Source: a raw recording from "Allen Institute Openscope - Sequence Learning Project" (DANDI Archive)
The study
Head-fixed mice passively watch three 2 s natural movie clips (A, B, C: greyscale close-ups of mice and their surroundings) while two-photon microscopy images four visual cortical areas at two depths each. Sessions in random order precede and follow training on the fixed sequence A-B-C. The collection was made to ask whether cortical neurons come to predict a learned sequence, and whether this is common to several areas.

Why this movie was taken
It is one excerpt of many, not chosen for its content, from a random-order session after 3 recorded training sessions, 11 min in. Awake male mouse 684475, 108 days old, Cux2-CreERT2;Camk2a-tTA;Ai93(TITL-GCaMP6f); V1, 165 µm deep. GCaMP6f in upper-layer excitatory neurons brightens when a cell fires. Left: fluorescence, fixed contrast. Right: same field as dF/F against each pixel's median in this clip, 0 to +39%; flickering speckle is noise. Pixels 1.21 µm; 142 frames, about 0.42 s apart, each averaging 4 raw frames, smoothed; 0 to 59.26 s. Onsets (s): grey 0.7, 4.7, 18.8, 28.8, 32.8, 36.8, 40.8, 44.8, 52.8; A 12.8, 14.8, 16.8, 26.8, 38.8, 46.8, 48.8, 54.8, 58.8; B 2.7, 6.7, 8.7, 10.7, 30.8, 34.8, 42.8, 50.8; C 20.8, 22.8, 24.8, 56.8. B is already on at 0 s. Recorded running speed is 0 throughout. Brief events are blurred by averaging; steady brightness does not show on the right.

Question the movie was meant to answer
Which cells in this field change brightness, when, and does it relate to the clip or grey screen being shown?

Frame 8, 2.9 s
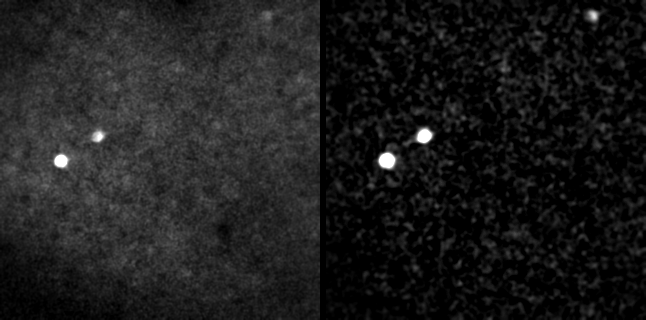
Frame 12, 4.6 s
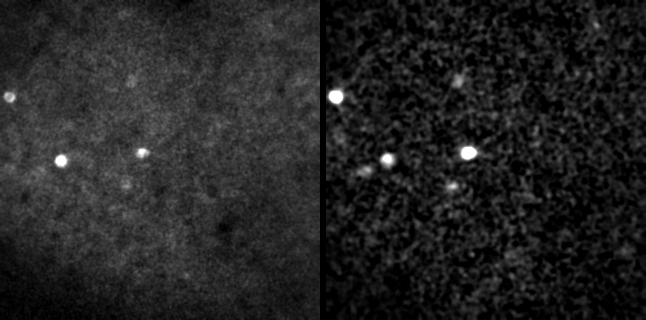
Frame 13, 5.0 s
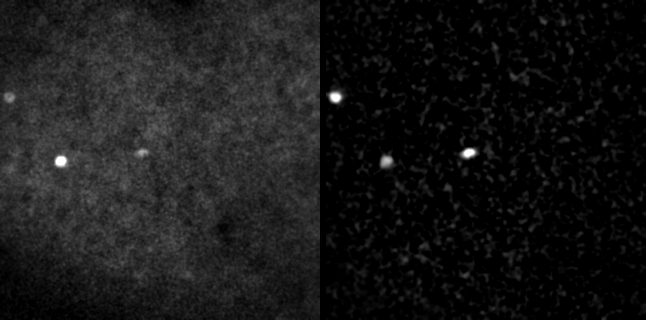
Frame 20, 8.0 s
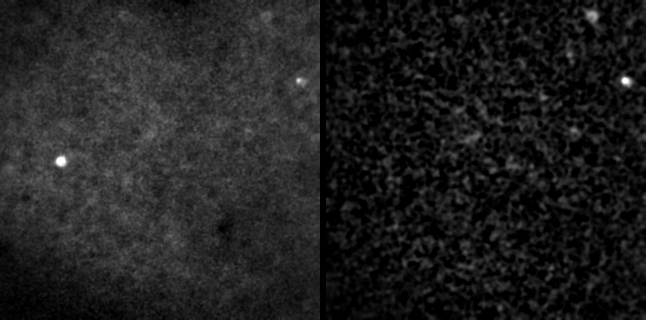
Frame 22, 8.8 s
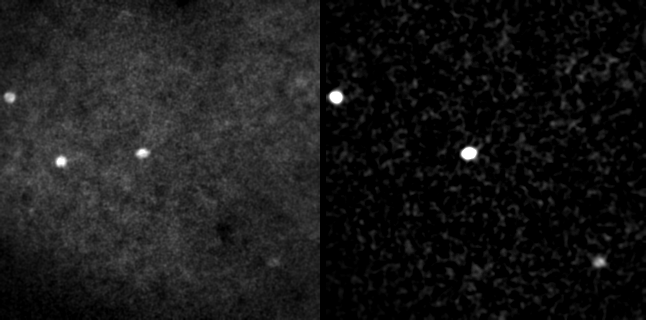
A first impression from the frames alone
Isolated firing clusters in the second half of grey screens, before a clip whose start time is predictable. Seen in frames and notes: sparse somatic events start near 2.5 s (1.8 s into grey), 20.2 s (1.4), 30.3 s (1.5), 38.7 s (1.9), 42.5 s (1.7), 46.2 s (1.4) and 54.6 s (1.8), so seven of nine greys, plus a weak right-edge spot at 42.0 s. Fewer cells start in the first second of grey. Two cells repeat at this phase: the burster's neighbour (2.5 and 54.6 s) and the upper-left neuron (38.7 and 42.5 s). The notes treat each event as spontaneous. From the listed onsets, every grey lasts 2 s and is always followed by a clip, so the timing of the next clip is predictable even though its identity is not. Inference: this could be timing expectation, recovery from post-clip suppression, a slow offset response, or arousal. Caveats: the pattern is post hoc, several events are faint, and frames were not all inspected equally.

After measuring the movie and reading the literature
Late-grey firing before clips: not above chance
A few brain cells did brighten near the ends of blank screens in one recording, but not clearly more often than chance, many of those frames may overlap the start of the next clip, and four other recordings did not show it.

The tests this idea needs most, the whole session at raw frame rate, before versus after training and greys of varied length, cannot be run on these excerpts. Those that can be run do not support it.

The first reader saw scattered neurons light up in the second half of seven of nine greys and asked whether V1 might anticipate the next clip. Several flashes are real: the burster's neighbour, a right-of-centre cell, the upper-left neuron at 42.5 s and two edge cells. Those at 38.7 and 46.2 s are close to noise; 139 of 142 frames hold some peak of similar strength.

One rule applied to the movie also gives seven of nine greys with a late onset, but shifted events give 6.1 (p=0.45), and 5.4 (p=0.23) without two cells locked to clip B. Jittered events give 5.2 (p=0.15). The first second of grey is not as quiet as described: the burster's burst starts 0.56 s into a grey.

Averaging could have made part of the pattern. Each frame covers 0.42 s, and the neighbour and upper-left cell peak one frame later, after clip B has begun. Dropping frames that straddle clip onset leaves four late against three early greys; treating stamps as frame centres gives four against four. The true convention is unknown, so a clip-evoked contribution is possible, not shown.

Against my reading, one contrast among stronger events in this movie reaches p=0.01 by shift and 0.05 by jitter, or 0.07 once the burster is counted, and without the clip-B pair the last half second of grey holds more onsets per frame than that phase of clips (0.78 against 0.30). These were post hoc and vanish with the other stamp convention or without straddling frames. The shift test is also conservative, because clips are busier than grey.

The method does find real locking: the clip-B pair fires late in B in 18 of 18 counted onsets, matched by no shift. In four other movies with grey, two from this mouse, the pattern is absent: 11 late against 15 early of 24 greys, and 18 against 18 of 33 with this movie included.

The premise fails too. Grey can follow grey (four cases in three movies), so a clip is not guaranteed after 2 s.

The nearest work I opened reports L2/3 V1 cells ramping to the end of a grey gap, already before training (PMC10849505); a second attributes such ramps in medial visual cortex to relaxation from the stimulus (PMC13496207). I found no paper from this dataset. My judgement is chance timing, possibly helped by frame blur; a small ramp is not excluded.

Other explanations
1. Recovery or ramp-up after clip offset, about 10%. For: published in mouse visual cortex without learned timing. Against: no detected cell starts late in more than 2 of 9 greys in the main movie; brief single transients; 0 of 4 other movies.
2. Slow offset response, about 3%. Against: no cell repeats across most greys.
3. Arousal, about 1%. Running is 0 throughout the main movie; pupil not available, so untested.
4. Learned timing expectation, about 1%. Training came earlier, but the tests it needs (whole session, before versus after training, variable grey length) cannot be run here. The premise is also wrong: grey follows grey in four transitions in three other random-order movies, so a clip is not certain at 2 s, though a change point is regular. Late in the first grey of those pairs there is no consistent rise (very few cases).

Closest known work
PMC10849505 (opened) is nearest: L2/3 mouse V1, passive sequences; a population ramps to the end of an 800 ms grey gap, already at baseline and unchanged by training. Same: layer, area, passive viewing, late-grey activity. Differs: gratings, fixed gap, averaged trials.
PMC13496207 (opened by search terms): ramp-up in 0.5-2.5 s grey intervals in area PM and parietal cortex of naive mice; attributed to relaxation from the stimulus, not prediction. Differs: area, 0.2 s audiovisual stimuli.
PMC12094227 (opened by search terms): visual cortical firing ramps between images and through omissions, also under passive viewing. Differs: spikes, 250 ms images, task-trained mice.
Nothing is left as new here, since no excess was shown.

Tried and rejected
Motion as a cause: shifts too small. Negative-going events: 20 against 104 positive, so the loose threshold includes some noise. Three thresholds, with and without the late-B pair and burster, two shuffles, two stamp conventions, straddling frames kept or dropped, movies alone and pooled: no late-grey count beat chance. The late-minus-early contrast fell to 0.05 or below only at z>7 in the main movie with start stamps (0.01, 0.05), and in one LM movie at z>9 (p=0.03, three late events in a single grey); none corrected for the many cuts. Cells late in two greys: two in the main movie, one resting on z about 4.5, and three in the other movies. Checks failed on a script error.

